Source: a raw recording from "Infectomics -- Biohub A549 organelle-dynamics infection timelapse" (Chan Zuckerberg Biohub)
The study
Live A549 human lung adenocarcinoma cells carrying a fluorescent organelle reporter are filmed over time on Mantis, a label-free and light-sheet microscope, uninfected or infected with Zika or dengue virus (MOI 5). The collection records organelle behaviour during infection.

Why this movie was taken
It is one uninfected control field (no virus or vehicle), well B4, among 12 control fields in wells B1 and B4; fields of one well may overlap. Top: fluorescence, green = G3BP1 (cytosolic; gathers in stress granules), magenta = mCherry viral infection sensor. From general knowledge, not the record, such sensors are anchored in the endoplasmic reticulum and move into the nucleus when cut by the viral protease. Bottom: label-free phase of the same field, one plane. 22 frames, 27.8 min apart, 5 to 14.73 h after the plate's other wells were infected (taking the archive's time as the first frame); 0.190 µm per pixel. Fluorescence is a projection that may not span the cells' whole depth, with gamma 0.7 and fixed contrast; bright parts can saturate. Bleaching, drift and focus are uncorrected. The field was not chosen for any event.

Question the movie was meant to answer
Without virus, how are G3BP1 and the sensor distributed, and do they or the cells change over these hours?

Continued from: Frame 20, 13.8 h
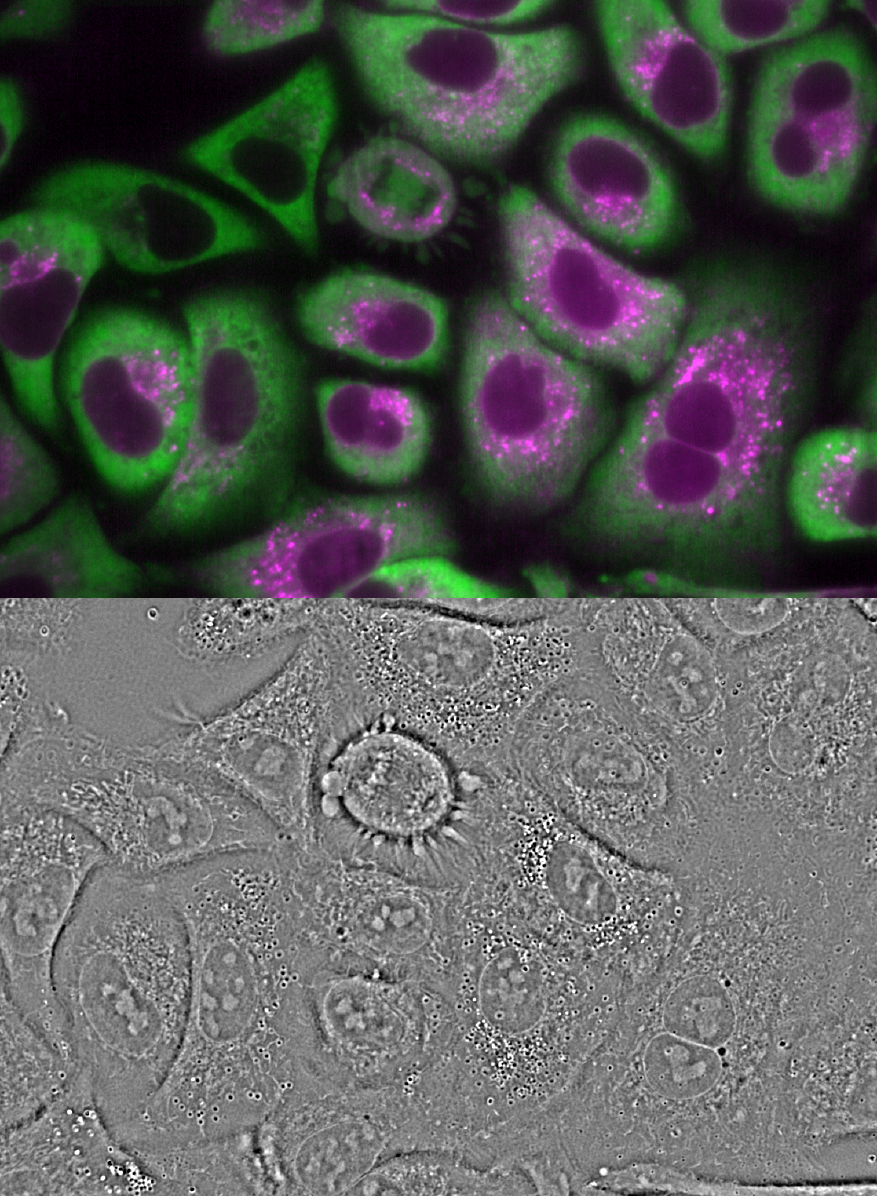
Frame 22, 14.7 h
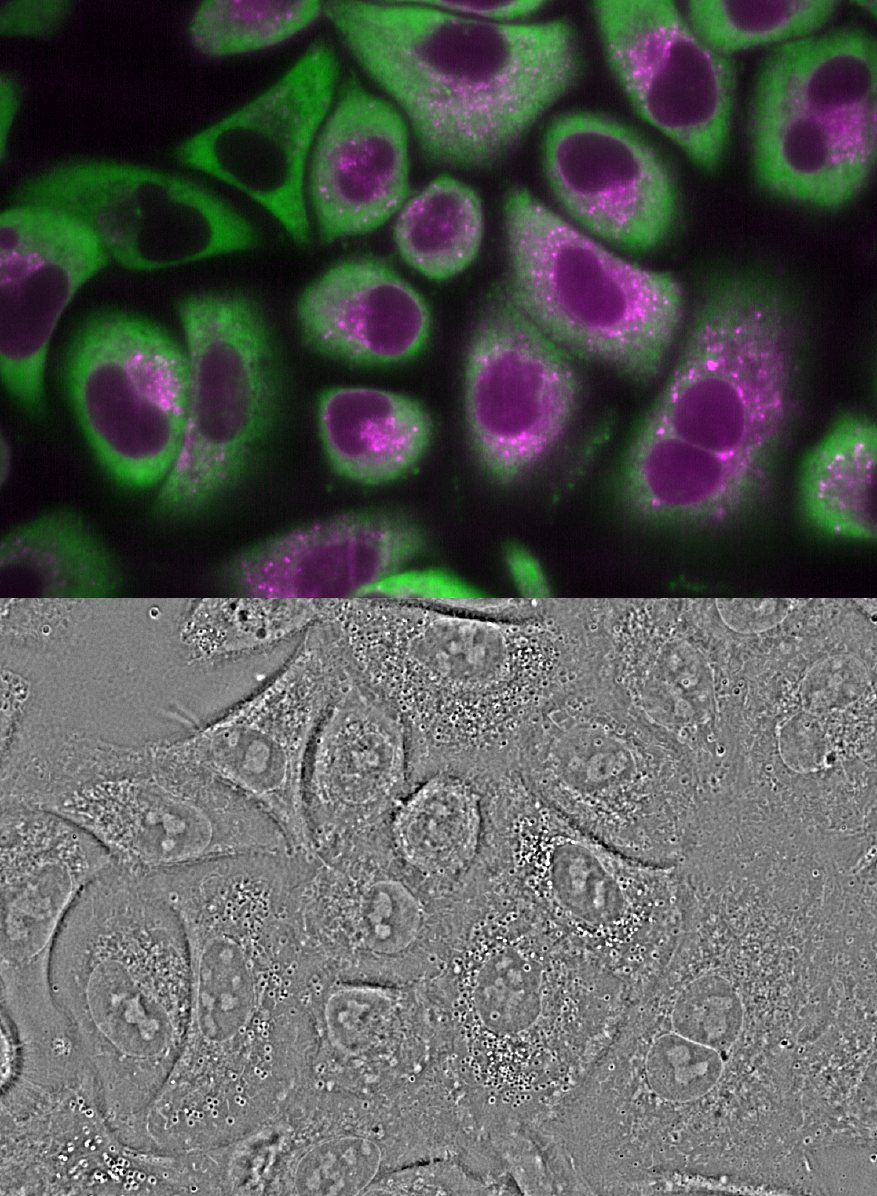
The fourth division finishes, and its daughters are already re-entering interphase. By 14.3 h two cells replace the anaphase cell, each with a zone that excludes G3BP1, so their nuclear envelopes have probably closed. The daughter beside the triangular neighbour flattens first, while its sister, on the side facing the tapered cell, stays small and rounded. Clumped sensor indents the sister's lobed nucleus; by 14.7 h the nucleus is rounder and the clumps have broken into puncta around and over it, probably as organelles redistribute and the nucleus expands. In the third division's lower daughter, the bilobed nucleus becomes one larger, notched body.

Thin margins fade and G3BP1 outlines shrink in several cells by 14.7 h, but phase still shows them spread, so a shifted fluorescence plane is likelier than retraction.

Across the movie, four divisions occur without stress granule assembly; the lone G3BP1 focus in one cell, present since 5.5 h, neither spreads nor multiplies. Newborn nuclei carry modestly more sensor than their mothers did, 1.3 to 1.7-fold, with puncta often lying over them; in the first division this falls back within about four hours. Organelle movement, mitosis and this small post-mitotic excess therefore belong to the uninfected baseline.

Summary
Uninfected A549 cells keep G3BP1 dispersed in the cytosol. Known biology says stalled translation initiation would gather it into stress granules with released mRNA (PMC10824102). The mCherry sensor, presumably ER-anchored until viral protease cuts it, is brightest in perinuclear puncta here, with a fainter pool on the nuclear envelope and ER-like membranes and dim nuclear signal.

Against this steady background, the cells move, remodel organelles and divide. Four mitoses occur: rounding is seen at 6.4 h with daughters by 7.3 h, a plate-like band at 8.2 h with daughters at 8.7 h, rounding at 12.4 h with daughters by 12.9 h, and rounding at 13.3 h, anaphase at 13.8 h and daughters by 14.3 h. G3BP1 enters the former nuclear space once the envelope breaks down, and is excluded again as daughter nuclei re-form. Daughters inherit sensor puncta, which clump and later spread or regather beside the nucleus as the cells flatten. In the nondividing binucleate cell, puncta pack modestly by 5.9 h, spread by 8.7 h and keep shifting, so their arrangement is reversible.

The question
The movie answers the question clearly for this field's overall pattern. G3BP1 stays diffuse and cytoplasmic from 5.0 to 14.7 h; one tiny focus beside the nucleus of a droplet-filled cell, followed from 5.5 to 14.7 h, neither spreads nor multiplies and is not a stress granule response. The sensor stays mainly punctate and varies greatly between cells. Its typical nuclear level holds at about 0.6 to 0.7 of the surrounding cytoplasm throughout. One of 15 measured nuclei, a recent daughter, reaches 1.3 at 14.7 h, without a rise in its nuclear level. In a dengue-infected field of the same experiment, 8 of 24 measured nuclei exceed 1.3 by 14.7 h, some about sixfold, so a real protease signal would have been seen. Newborn nuclei do carry 1.3 to 1.7 times their mother's sensor (7.3, 13.3 and 14.7 h), falling back by 11.0 h in the first division. The cells themselves do change, through motility, organelle redistribution and division (6.4–7.3, 8.2–8.7 and 12.4–14.3 h). Small drifts or faint granules could be missed, because bleaching is uncorrected and the fluorescence plane probably shifted at 5.9 and 14.7 h. One field cannot represent all controls.

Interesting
1. The sensor forms mobile puncta without virus, although some lines nuclear boundaries and forms ER-like strands in mitosis (6.4 h). It may accumulate in lysosomes after ER turnover, where mCherry persists (PMC3931630), or in the Golgi area. Mobility is certain; identity is a guess. LAMP1, Golgi and ER markers, with lysosomal or autophagy inhibitors, would discriminate. Nocodazole or dynein inhibition would test whether microtubule transport redistributes them.

2. Nuclei are often notched where puncta cluster, including before division (5.0 h) and in new daughters (13.8–14.3 h). Organelles around the centrosome may mould the nucleus, or may simply occupy an existing hollow. The association is fairly sure, causation weak. Centrosome and lamin markers, with organelle dispersal, would test it.

3. The third and fourth dividing cells were neighbours with similar notched nuclei at 5.0 h, and were first seen rounded about 55 min apart. They could be sisters keeping cell-cycle timing, or this could be chance; confidence is low. Longer lineage tracking with a FUCCI reporter, compared with random neighbours, would tell.

